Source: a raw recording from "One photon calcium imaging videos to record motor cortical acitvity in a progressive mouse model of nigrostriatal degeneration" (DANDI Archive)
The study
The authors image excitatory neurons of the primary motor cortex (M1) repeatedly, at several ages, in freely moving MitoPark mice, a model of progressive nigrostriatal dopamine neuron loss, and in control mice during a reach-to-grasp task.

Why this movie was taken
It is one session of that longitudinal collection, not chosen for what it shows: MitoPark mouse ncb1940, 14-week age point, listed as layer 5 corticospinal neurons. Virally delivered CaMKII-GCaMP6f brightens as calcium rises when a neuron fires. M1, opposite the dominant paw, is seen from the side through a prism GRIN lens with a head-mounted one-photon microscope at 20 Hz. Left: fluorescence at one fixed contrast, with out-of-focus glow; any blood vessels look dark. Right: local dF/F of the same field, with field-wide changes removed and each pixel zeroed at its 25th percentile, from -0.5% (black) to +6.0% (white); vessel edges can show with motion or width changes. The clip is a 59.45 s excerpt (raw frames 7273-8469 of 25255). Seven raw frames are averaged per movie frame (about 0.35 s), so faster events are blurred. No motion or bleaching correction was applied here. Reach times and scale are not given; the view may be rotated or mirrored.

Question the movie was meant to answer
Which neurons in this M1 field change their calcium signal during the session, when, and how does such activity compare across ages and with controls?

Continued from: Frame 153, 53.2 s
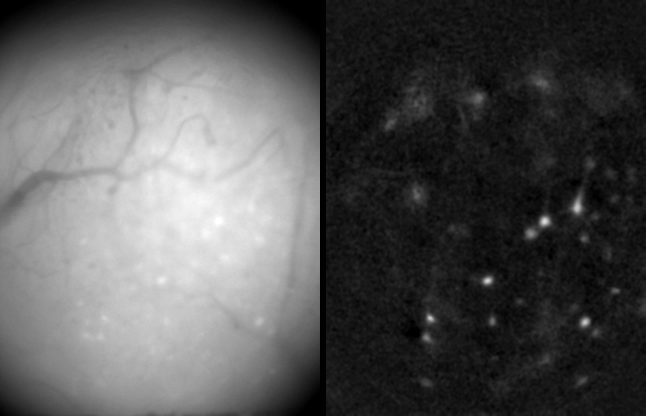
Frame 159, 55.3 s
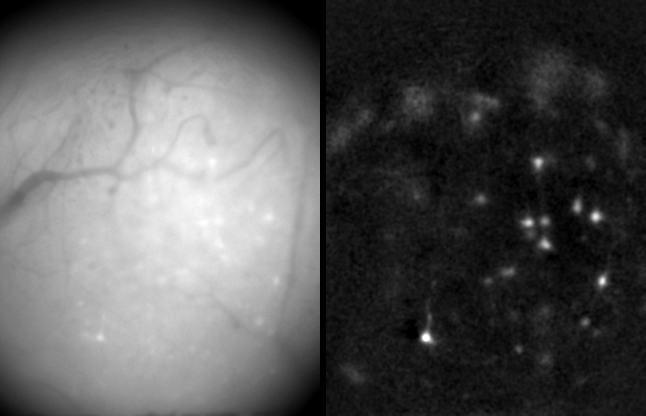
Firing passes between neighbouring neurons at mid-depth, extending the stepwise recruitment to nearly 5 s. As the two mid-depth somata active at 53.2 s dim, two adjacent cells appear by 53.9–54.2 s and strengthen through 54.9 s. Similarly, the pyramidal neuron peaks around 53.5–53.9 s, then its dendrite fades ahead of its soma while the cell beside it rises and overtakes it. Such handovers suggest separately timed inputs; local inhibition could contribute but is not visible.

One deep neuron, just visible from about 52.8 s, climbs without pause and shows a soma and thin apical process by 54.2 s, both still clear at 55.3 s. Its raw fluorescence rises too, favouring sustained spiking with calcium entering the dendrite. The process crosses the site of the spot just above it at 53.2 s. That spot fades while this soma climbs, and it fired without it at 28.3 and 44.1 s, so it is a separate deep cell. Another soma beside the long vessel also climbs steadily from 53.5 s.

A diffuse radial column glows from 53.5 s, probably defocused cells or dendrites; a compact superficial source emerges within it by 54.9 s.

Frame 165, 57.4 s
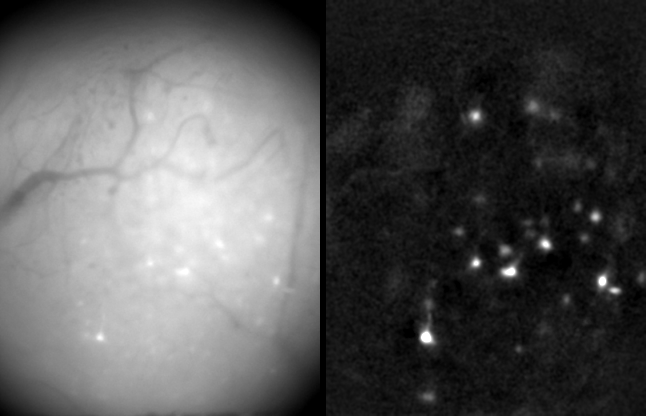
Firing moves deeper within the mid-depth population, while the deep pyramidal neuron keeps its soma and apical dendrite loaded with calcium, as sustained spiking would. The earlier mid-depth pair fades as an adjacent deeper cell peaks around 56.0–56.7 s. Off to one side, another soma flares at 56.0–56.3 s and is almost gone by 57.4 s, while a deeper cell near it rises. A third source climbs steadily over about 2 s, also in the raw fluorescence, suggesting a spike train; its short oblique process, clearest at 56.7 s, could be a dendrite. The soma beside the long vessel climbs in the same unbroken way through 57.4 s, becoming one of the strongest in the field.

The superficial source near the upper vessel sharpens from haze and peaks around 56.3–56.7 s, so that glow was at least partly neuronal. By 57.4 s a spot swells along the deep neuron's process while the soma merely continues its slow climb, modestly favouring a separate source there.

The flat source returns at 57.0 s and is distinct in the raw fluorescence by 57.4 s, without the line along the long vessel, again favouring a neuron.

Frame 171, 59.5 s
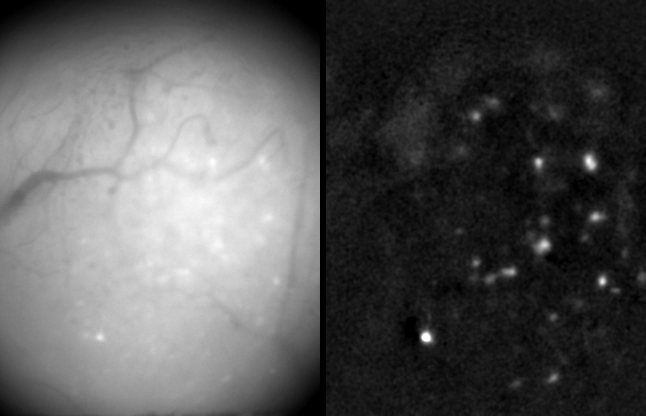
Firing moves from the mid-depth group to two superficial sources near the vessels, the same two that fired together at 44–45 s. The mid-depth source with the oblique process dims over about 2 s as smaller sources beside it appear by 58.4–58.8 s. One superficial source rises from 58.1 s and is bright by 58.8 s; the other follows at 58.8–59.1 s, the reverse of their earlier order. Both show in the raw fluorescence, favouring spike bursts with staggered onsets. A haze spanned their sites beforehand, perhaps defocused activity or a vessel edge.

The deep pyramidal neuron keeps a bright soma while its apical process fades, consistent with slowing firing and faster dendritic clearance. The spot on that process has gone by 58.1 s, when the soma is still near its peak, so it was not simply following somatic firing. A central soma dims, then brightens and broadens at 59.5 s, perhaps as a neighbour joins, and two deep sources appear.

At 14 weeks this field therefore still shows sparse, shifting recruitment, in which many cells return after silent periods. Without reach times, other ages or controls, neither behaviour nor dopamine loss can be linked to it.

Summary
M1 pyramidal neurons sum inputs and spike; calcium enters, GCaMP6f reports it, and the signal decays as calcium clears. In this field, about eight sources were typically active at once, and most of the visible tissue stayed near baseline. One deep cell was active in two long bouts, about 7–22 and 33–45 s, while most others brightened for one to a few seconds and many fired again later. Activity dipped near 5, 9.8, 26.2, 35.5 and 49.7 s, each time followed by partly new recruitment; the broadest, with about fifteen sources, came at 39–40 s. Group members began with staggered onsets and stopped separately. Adjacent somata exchanged activity at 14–16.4 and 53–55 s. Soma-dendrite shapes at 18–20, 45 and 52–59 s indicate pyramidal cells with apical dendrites directed toward the vessel-rich side, probably the pia. Brief tissue shifts, at most about a tenth of a soma width, outlined vessels, notably at 33.9–34.3 s. By 59.5 s, one deep pyramidal soma and two superficial sources were prominent.

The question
Partly. The movie shows which sources change and when: the deep pair and mid-depth soma at 16.4 s, the mid-depth row at 29.0 s, the central soma at 1, 24.5, 39 and 47 s, and the deep pyramidal cell and superficial sources at 59.5 s. Many also brighten in raw fluorescence, supporting real calcium changes. Frames near 34.3 s are less secure because the tissue shifted, and superficial haze remains ambiguous. Corticospinal identity comes only from the listing. One minute at one age, without reach times or controls, cannot show task relation, change with age or an effect of dopamine loss. One-minute clips from a 14-week control and from this mouse at 18 weeks show similarly sparse, shifting activity, too few to compare groups.

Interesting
1. Onsets cluster more than chance. Independently shifting each cell's onsets in time rarely reproduces this clustering (p about 0.004), though it weakens to p about 0.07 when frames with tissue movement are left out. The number of active cells, including its lulls, does not vary more than chance allows. The control clip clusters too, while this mouse's 18-week clip does not. Shared thalamic or cortical input, or changing behavioural state, could produce it. Confidence is low to moderate; test with full sessions, video and motion correction.

2. The deep cell of the two long bouts (peaks near 12 and 36.5 s) is quiet by 49 s, several seconds before the pyramidal soma beside it brightens from about 52.5 s. Its site is equally dark at 31.5 s, when that neighbour is silent, so the darkness marks real quiet relative to a raised baseline, not the neighbour's glow, and a direct handover is unlikely. Slow changes in input or excitability could produce such bouts. Confidence is moderate for the bouts, low for the cause; test with longer traces and electrical recording.

3. Apical signals fade before somatic ones (20–24, 45–47 and 53–56 s). Scaled to its own peak, the process of the deep neuron fell to about 50% by 22.4 s, against 70% in its soma. Faster kinetics in dendrites than somata are known from layer 5 neurons in visual cortex (PMC6974354); weakening back-propagation could add to this. Confidence is moderate for the pattern and low for the mechanism, since overlapping out-of-focus light differs between soma and dendrite. Test with faster two-photon imaging of soma and dendrite.

